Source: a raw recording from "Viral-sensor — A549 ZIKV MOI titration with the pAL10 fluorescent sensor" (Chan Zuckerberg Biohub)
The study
Live A549 human lung adenocarcinoma cells carrying a fluorescent Zika-virus sensor were filmed on a Dragonfly confocal: an uninfected control well and wells infected at MOI 0.2, 1 or 5, with 16 fields per condition for this marker.

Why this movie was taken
It is one field of the MOI 1 well (05), part of a viral-sensor timelapse collection, and was not chosen for what it shows. Left: pAL10 fluorescence (white). From general knowledge, not the record, such sensors are anchored in the endoplasmic reticulum and move into the nucleus once cut by the viral protease. Right: label-free phase, one plane of the same field. 0.412 µm per pixel; 100 frames, 30 min apart, 0 to 49.5 h after the first frame; time since infection is not recorded. Fluorescence is a projection that may not span the full cell depth, shown at fixed contrast with gamma 0.7; the brightest parts can saturate. No bleaching, drift or focus correction. Fields of one well may overlap and are not independent replicates.

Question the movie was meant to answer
Does the sensor's brightness or location within cells change over time at MOI 1, in which cells and when, and does cell appearance or number change?

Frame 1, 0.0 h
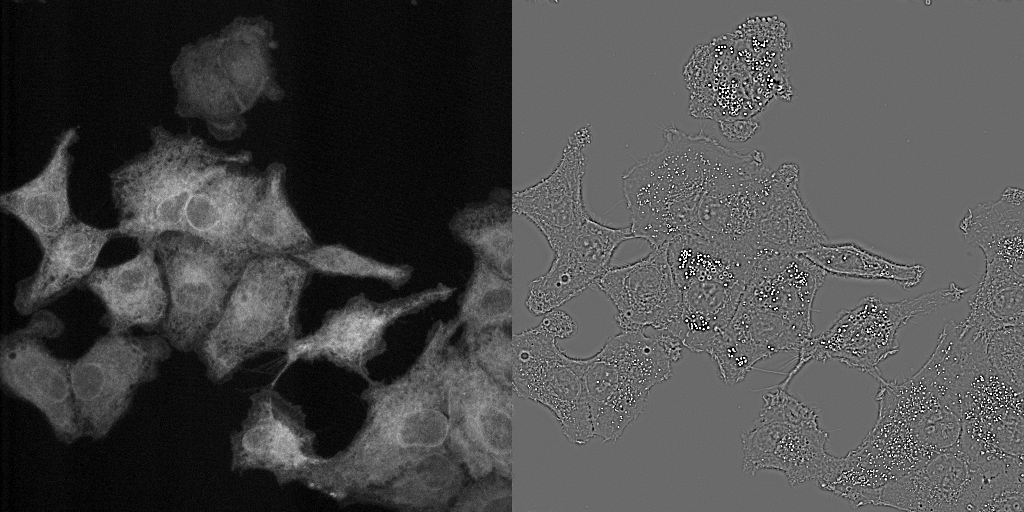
These A549 cells hold the pAL10 sensor almost entirely in their cytoplasm, as expected if it is still tethered to the endoplasmic reticulum (ER) and mostly uncut. It forms a fine meshwork thinning toward the cell margins and a sharp rim around several nuclei, where the outer nuclear membrane is continuous with the ER, while most visible nuclear interiors are dimmer than the surrounding cytoplasm.

In other work, Zika virus enters by endocytosis, its RNA is translated into a polyprotein at the ER, and the viral NS2B-NS3 protease cuts that polyprotein while the ER is remodelled into replication sites. A sensor of this type should be cut by the same protease, freeing its fluorescent part to enter the nucleus, so nuclear gain would report viral protein activity rather than entry itself. At MOI 1, random delivery would leave roughly a third of cells without an infectious particle in the first round, so responses should be staggered.

The cells are spread in subconfluent islands, joined by thin processes, with no obvious rounding or lysis. Sensor level already differs between cells, probably through expression and thickness. Refractile granules crowd some cells, perhaps lipid droplets or lamellar bodies; they do not by themselves indicate infection.

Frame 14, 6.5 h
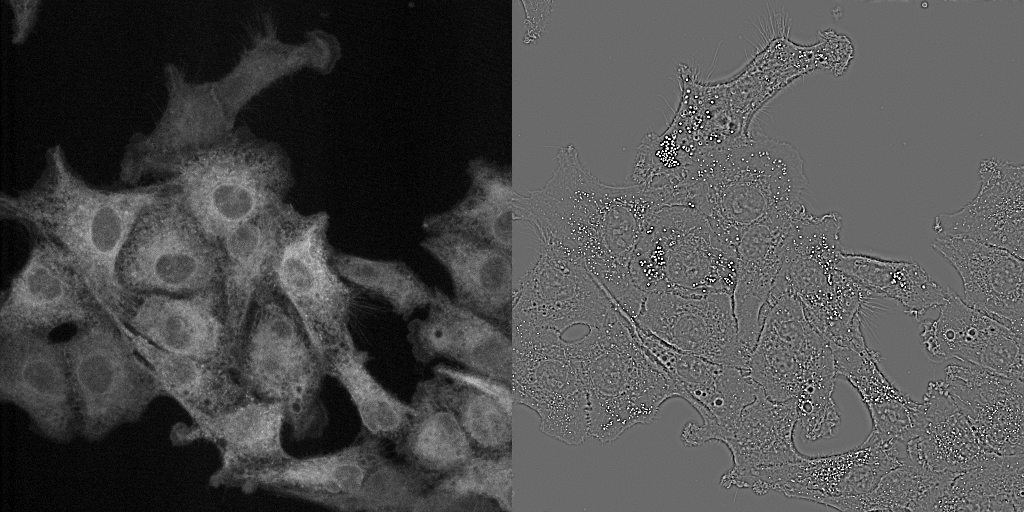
The sensor still shows no sustained move into nuclei. Most nuclei that can be made out remain dimmer than the surrounding ER-like meshwork, and the central cell's nucleus is now more clearly dark than at the start. That fits little cutting by the viral protease so far, but it cannot separate uninfected cells from cells still early in infection.

What changes is the cells' arrangement. They crawl and spread within hours, drawing the scattered cells into a more continuous sheet. The faint upper pair elongates, trails fine fibres and meets the main island, probably through actin-driven protrusion and cell contact.

Near the lower right edge, a cell rounds at 5.5 h with a sensor-free patch at its centre, where two compact neighbouring cells lie by 6.5 h. This is probably mitosis, with condensed chromosomes excluding the ER.

A few cells now contain round vacuoles that exclude the sensor. These could be macropinosomes or swollen endosomes, and are not evidence of infection on their own.

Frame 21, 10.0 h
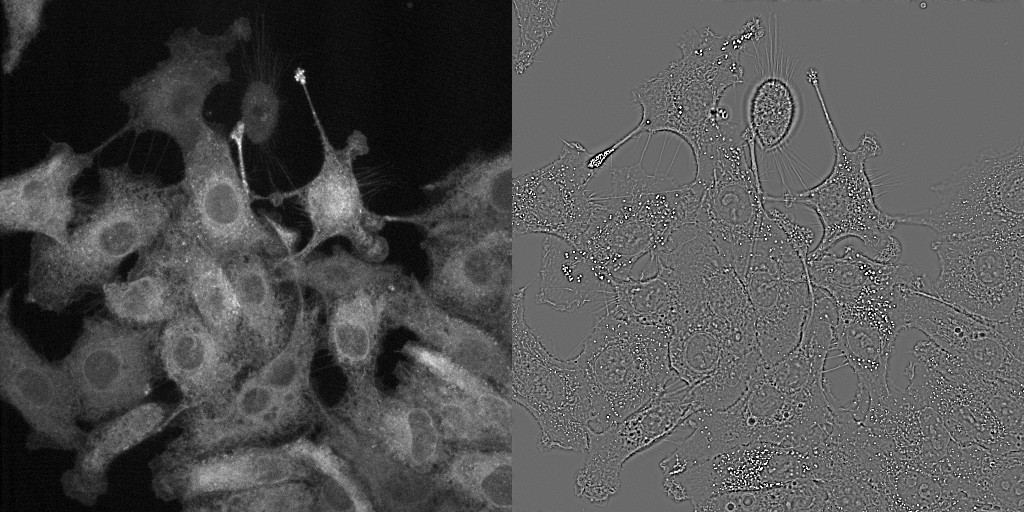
The sensor remains mostly tethered in the cytoplasm. The clearest nuclei stay darker than the surrounding ER, often with a sharp envelope rim, so no cell shows convincing protease release yet.

The cells are mainly migrating. The brighter cell on the island's upper right flank contracts, moves outward and by 9.0 h trails a thin process with a bulbous tip. Another cell is drawn out into a long strand between its neighbours. The intense tips and strand segments probably reflect cytoplasm packed into narrow tails, and patches where cells overlap add up in the projection; neither needs higher sensor expression. Gaps now open along the upper side, so the more continuous sheet noted earlier was temporary.

Between 9.5 and 10.0 h, one of the faint upper cells pulls in from an elongated shape to a refractile oval held by radiating retraction fibres. The speed and intact outline suggest mitotic rounding, though detachment or early death remains possible until it divides, respreads or breaks down.

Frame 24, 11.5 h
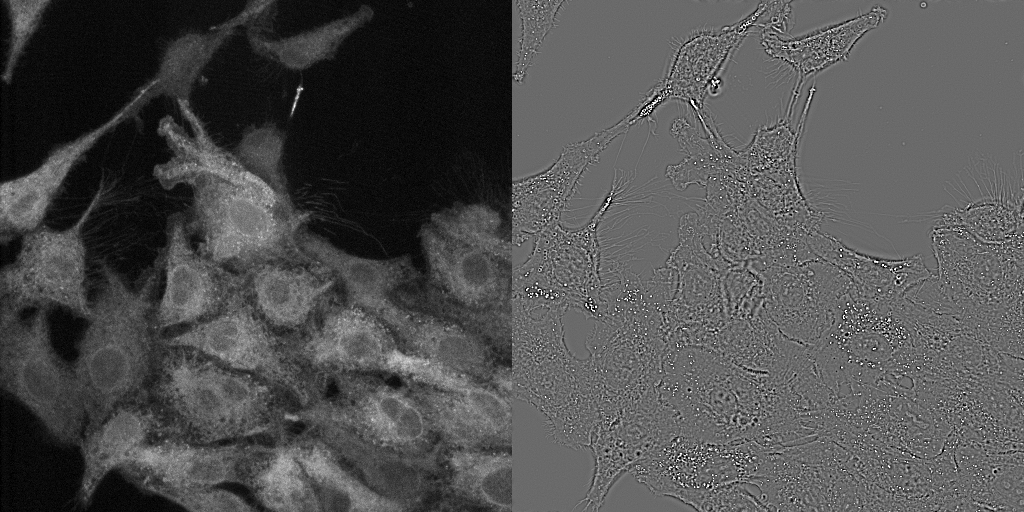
The faint upper cell has divided, settling the earlier uncertainty in favour of mitotic rounding. The oval becomes two joined bodies by 10.5 h, probably in cytokinesis, and these separate and respread within the next hour. One daughter elongates into open space and the other settles against the island, with thin strands still lying between them. This cell can therefore complete division at this stage, which doesn't show whether it is infected.

The sensor gives a first hint of cutting by the viral protease. In the island's uppermost cell, the nucleus climbs steadily from about 0.7 of the surrounding ER signal at 9.5–10.0 h to about 0.9 at 11.5 h. The brighter flank cell crawls back across this neighbour, so overlapping signal may add to the later part, but the rise starts before that. Most other nuclei remain dimmer than their ER. The flank cell's old process tip is left behind as an apparently detached, bright fragment.

Elsewhere, a granular central cell contracts by 11.0 h to a small, round, ER-bright body with a dark band at its centre, and can't be followed at 11.5 h. The band probably marks condensed chromosomes excluding the ER, so this cell too may be dividing. Trailing retraction fibres mark cells pulling apart.

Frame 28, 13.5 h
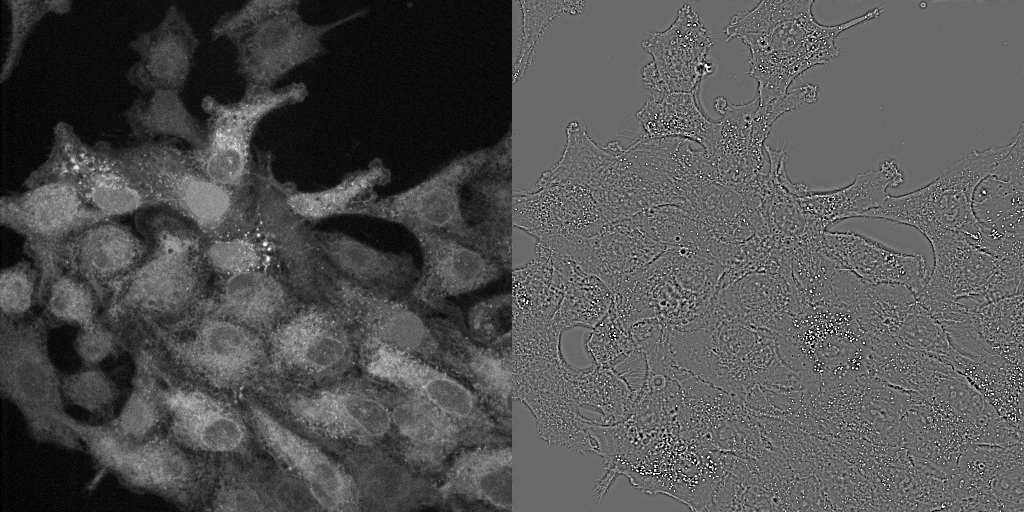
Several cells at and near the island's upper edge now give the first convincing sign of sensor cutting. In the uppermost cell, the nucleus overtakes its ER at about 12.0 h, reaches roughly 1.6 times that signal by 13.5 h and fills evenly. Two compact, ER-bright cells sit beside it from 12.0 h, around where the granular cell rounded up at 11.0 h, so they are probably its daughters; their nuclei fill by 13.0–13.5 h as the meshwork thins. One cell near the gap on the right and one in the lower left fill over the same hours, the latter outshining its cytoplasm by 12.0 h. The freed fragment is probably entering nuclei, which would report viral protease activity; uninfected cells filmed in the same experiment show no such filling.

Bright puncta gather beside the compact cells' nuclei, perhaps remodelled ER or lysosomes holding uncut sensor. Many other nuclei remain dim and rimmed, as staggered infection would predict.

Division continues: another faint upper cell and one at the left edge form paired round bodies, then respread. Beside the left-hand gap, a third rounds with a sensor-free centre at 13.0 h and probably becomes the two small bodies seen next.

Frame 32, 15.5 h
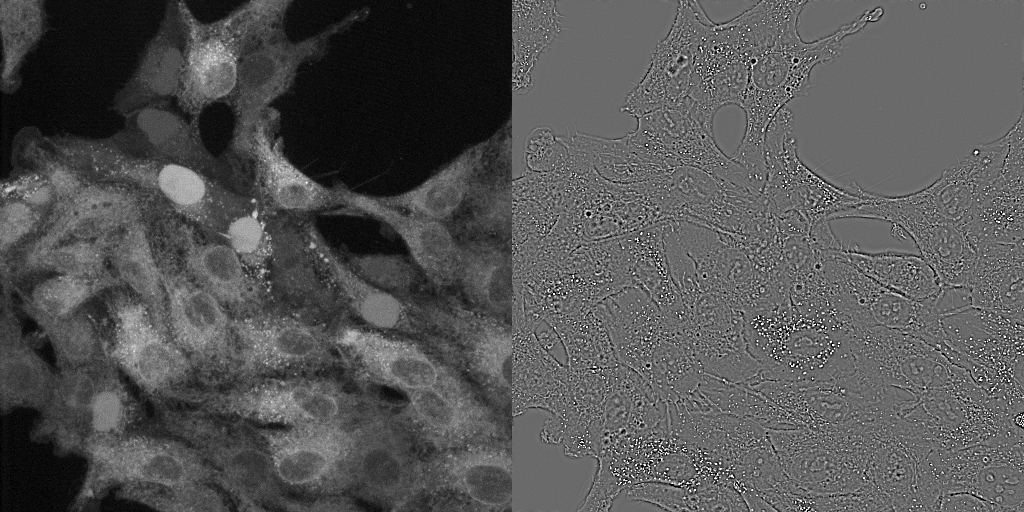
The first responding cells now look almost fully converted. In the uppermost cell the sensor concentrates in a bright, smooth nucleus while the ER meshwork fades to a faint haze, and the compact neighbour beside it follows by 15.0–15.5 h. Nuclear gain with cytoplasmic loss fits protease release and import better than increased expression. The bright flank cell crawls away while its neighbour's nucleus keeps brightening, so overlap cannot explain that signal.

More cells join. The nuclei near the gap and in the lower left stand out increasingly, and two faint upper cells' nuclei overtake their cytoplasm by 15.5 h. These two are the daughters of the faint upper cell that divided at 12.0 h. Sisters converting together suit a mother that was already infected when it divided, although separate infections remain possible. Most other cells, including the migrating flank cell, keep dim, rimmed nuclei.

Puncta persist beside the compact nucleus, strung along the cell margin; this material evidently has not redistributed to the nucleus. The responding cells that can be followed stay attached, without obvious lysis, so sensor conversion precedes any overt damage.

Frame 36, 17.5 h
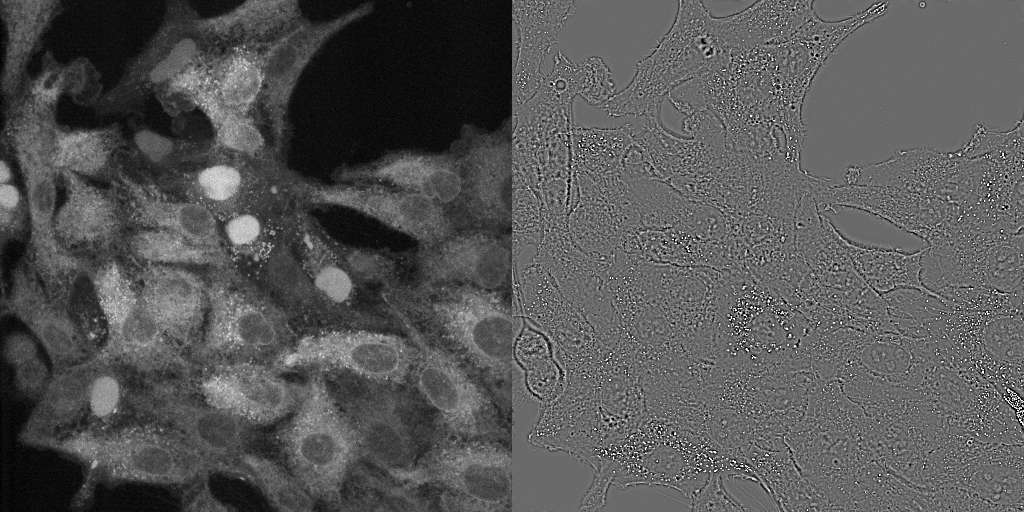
Sensor cutting is deepening in cells already committed and reaches a neighbour at the left edge. The second compact cell, whose nucleus had filled by 13.5 h, crawls to that edge with its puncta by 15.5–16.0 h. The cell next to it still had a rimmed nucleus at 14.0–15.0 h but fills by 16.0 h, and the adjacent pair is among the brightest by 17.0 h. They are therefore two cells converting at different times, and their contact would allow, but does not show, local spread. The nuclei beside the gap and in the lower left keep gaining signal, whereas the faint upper sisters' nuclei stay modest, probably because those cells carry less sensor.

Beside the other compact nucleus, bright strands pull in and leave discrete puncta, suggesting a vesicular or lysosomal pool that escapes nuclear import. Converted cells remain attached, and the uppermost one's nucleus becomes indented and rounder, perhaps squeezed by neighbours.

The migrating flank cell releases its anchorage, stretches toward the upper cell, then shortens against it by 17.5 h. Its nucleus now nearly matches its cytoplasm, which could be early cutting or overlap. Farther down the left edge, a faint cell appears as two joined rounded bodies at 17.5 h, probably cytokinesis, so division continues.

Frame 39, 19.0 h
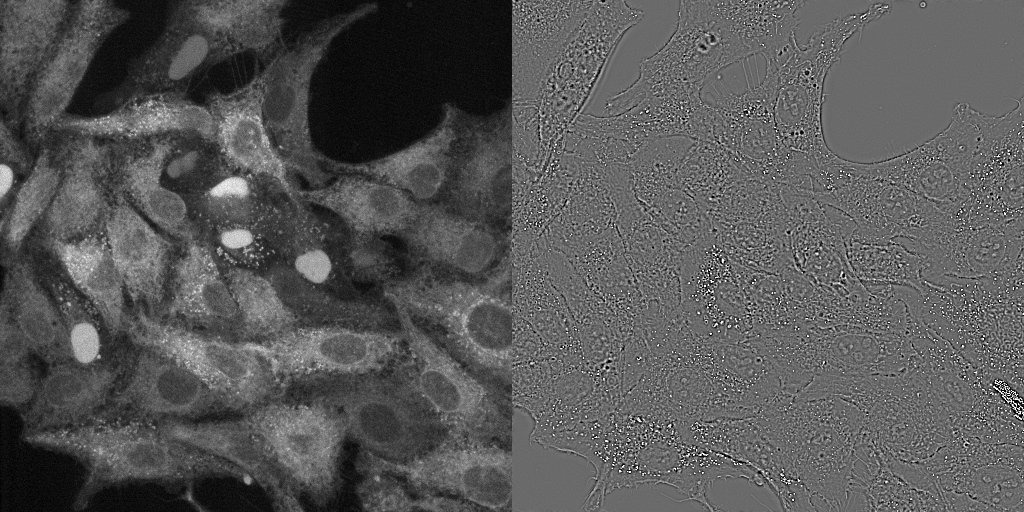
Converted cells now show a second change: some of their nuclei alter in outline while staying filled with sensor. The uppermost nucleus goes from rounded at 18.0 h to a wedge with a concave lower side by 18.5 h, the compact neighbour's nucleus flattens, and a faint upper nucleus looks notched by 19.0 h. In other work, Zika builds an ER-derived, ring-shaped replication compartment beside the nucleus (PMC13517270), and the hazy material against the uppermost nucleus's concave side could be such a body pressing on it. Crowding by neighbours remains possible. Part of the nucleus may also be lifting out of the imaged depth, because its summed signal falls by about a third from 17.5 to 19.0 h although its peak brightens. Puncta persist beside the compact nucleus.

No additional cell converts convincingly. The two overlapping granular upper cells draw apart, one stretching into a long strand; its nucleus only matches its cytoplasm, while the other's stays dim and rimmed. Overlap therefore probably contributed to the rise at 17.5 h.

The left-edge dividing pair has flattened by 18.0 h, and neighbouring cells spread to close the gap in the sheet. Converted cells remain attached.

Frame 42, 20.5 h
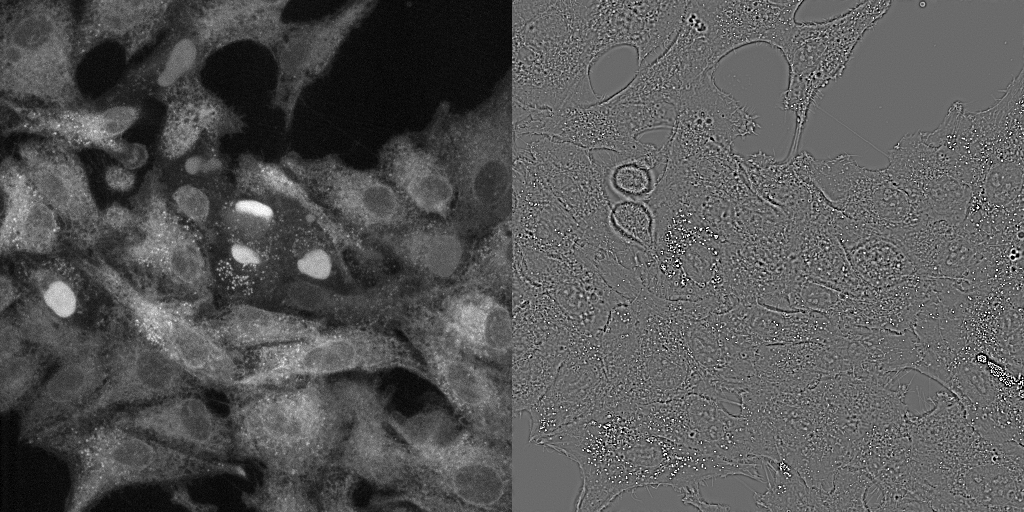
Nuclear deformation deepens in some converted cells but not all. The uppermost nucleus flattens from a wedge into a bar capping a smooth body of hazy sensor. The compact nucleus and the one beside the former gap also become indented, and the faint notched nucleus turns clearly two-lobed, whereas the lower-left nucleus stays a smooth oval as its cell crawls up toward the left edge. An ER-derived replication compartment or mechanical load could press on the affected nuclei. In the uppermost cell, though, the summed nuclear signal has dropped by about 40% since 17.5 h with no leak into the cytoplasm, so part of that nucleus may instead have tilted out of the imaged depth and remain visible as the haze. Puncta beside the compact nucleus persist as a distinct cluster.

New conversion is tentative. As a vacuolated neighbour pulls away, a nearby nucleus is exposed as brighter than its faint cytoplasm, and one on the right side fills evenly; both could be early cutting.

Between these and the left-edge cells, an unconverted cell retracts by 20.0 h and two rounded, refractile bodies occupy its place by 20.5 h. This is probably division, although rounding through detachment or death remains possible until they respread.

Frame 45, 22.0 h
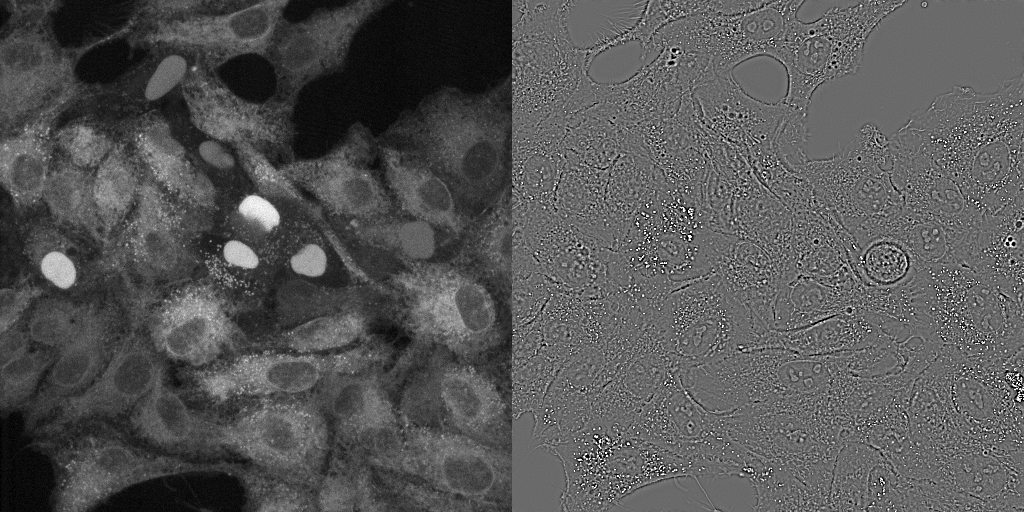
The converted cells' nuclei partly regain their shape, so their deformation is reversible. The faint two-lobed nucleus becomes a smooth oval by 21.5 h, the compact one also becomes oval, and the uppermost thickens from a bar to a cap as the hazy body beside it shrinks. The uppermost nucleus's summed signal also returns by 22.0 h to about its 17.5 h level, so part of its change was probably tilt out of and back into the imaged depth rather than lost sensor. Such quick reversal suggests changing mechanical load from the cytoskeleton, neighbours or perinuclear organelles; a fixed replication compartment is less favoured. The sensor stays nuclear throughout.

The right-side nucleus remains evenly filled and stands out more from its cytoplasm, supporting conversion. The exposed nucleus keeps a rim and is obscured by a spreading neighbour, so its status is unresolved.

The two rounded bodies respread from 21.0 h as small, sensor-bearing daughters, confirming division. Near the right-side nucleus, a sensor-poor cell rounds by 22.0 h, probably entering mitosis. A spindle-shaped cell shortens, showing perinuclear puncta around a dim nucleus, so puncta alone do not mark conversion.

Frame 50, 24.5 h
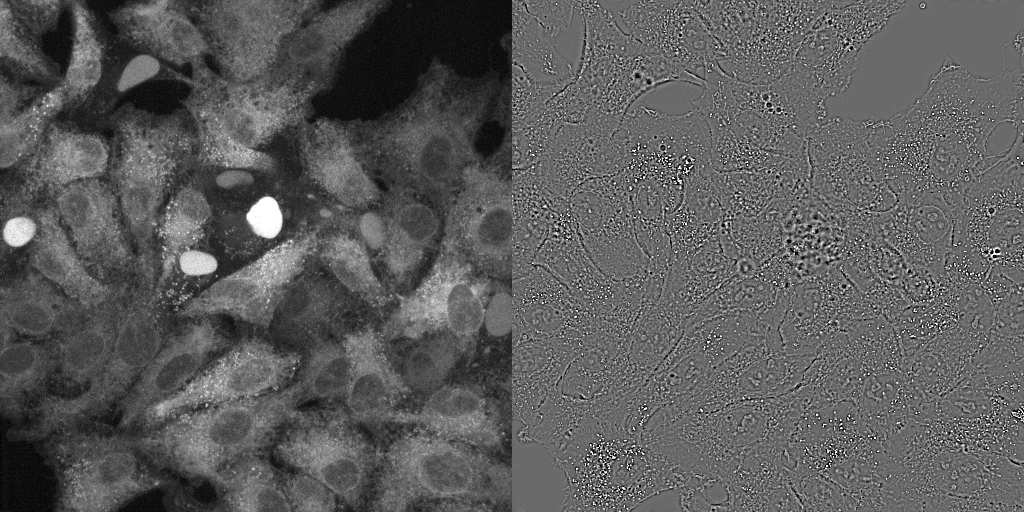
One converted cell, the one beside the former gap, has probably died, the first sign of overt damage in this group. Its sensor-filled nucleus holds until 23.5 h, then vanishes by 24.0 h as coarse, blebby material appears at its site in phase. This sudden loss suggests membrane rupture releasing the soluble fragment. The uppermost nucleus enlarges and brightens at the same step, so one nucleus sliding over the other is a less likely alternative. About ten hours separate this cell's nuclear filling from its disappearance; viral damage is plausible, but this doesn't prove the cause.

The neighbour below, with its sensor still in the ER, stretches toward the site, probably beginning to cover the vacancy. The uppermost nucleus dents again, then rounds out by 24.0 h, its projected area nearly doubling from 23.5 to 24.5 h. Release from pressure fits, as does a tilted nucleus swinging fully back into the imaged depth.

The sensor-poor cell divides into two rounded bodies by 23.5 h and respreads by 24.5 h. An evenly filled nucleus enters at the right edge from 23.0 h, so its conversion time is unknown.

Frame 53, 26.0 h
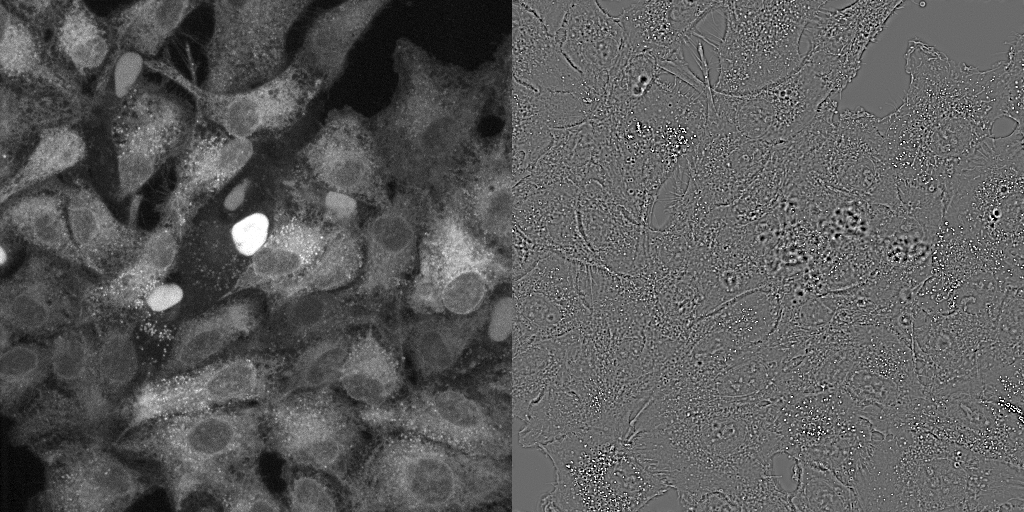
The dead cell's remains are breaking up and spreading over its living neighbours. Its single coarse, blebby mass at 24.5 h becomes three clusters by 25.0 h, which persist to 26.0 h. That supports disintegration over simple displacement of an intact cell, although the manner of death remains unclear. Sensor-bearing cells occupy the vacancy, and their movement may be pulling the fragments apart. Whether they engulf any cannot be seen.

No new cell converts convincingly. The remaining converted nuclei keep their sensor while their cells shift; the right-side one moves toward the remains and squares off, and the faint one becomes peanut-shaped at 25.5 h before tapering, again suggesting changing mechanical load. The compact cell's nucleus and puncta move together. The lower-left converted cell, which has crawled up to the left edge over the past eight hours, is now leaving the field with its nucleus still smooth and filled, so its loss will not mean death.

Unconverted cells, their nuclei still rimmed, remain highly motile. Two overlapping upper cells separate, and a neighbour pulls its tail free by 26.0 h, leaving a gap crossed by retraction fibres.

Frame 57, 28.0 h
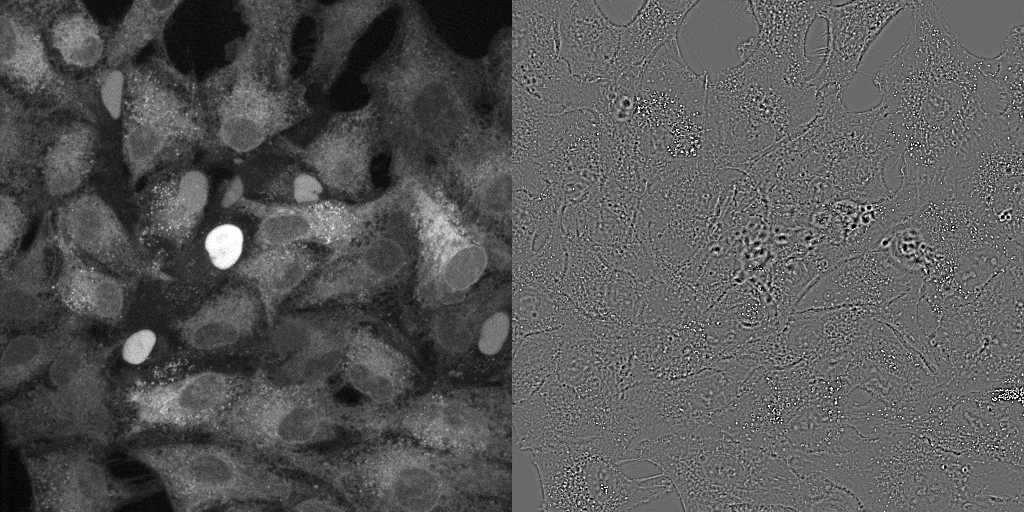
A new cell now converts in view, about 14 hours after the first responders. In the puncta-rich cell between the upper cells and the brightest nucleus, the nucleus nearly matches its ER at 26.0 h, fills evenly by 27.0 h and clearly exceeds the fading meshwork by 28.0 h. Conversion may therefore have been starting when I reported none at 26.0 h. Its puncta persist while the diffuse ER signal falls, again suggesting a pool that escapes cutting or import. Its place beside converted cells would suit infection by progeny virus from a neighbour, but a slow first-round infection is equally possible.

Older converted nuclei stay filled, although the brightest and the right-side ones become notched by 28.0 h. The faint one dims in that last frame, which could be focus or early loss.

The dead cell's fragments merge into a chain, then separate again by 28.0 h, probably dragged by living neighbours. Upper cells pull apart, opening rounded gaps in the sheet.

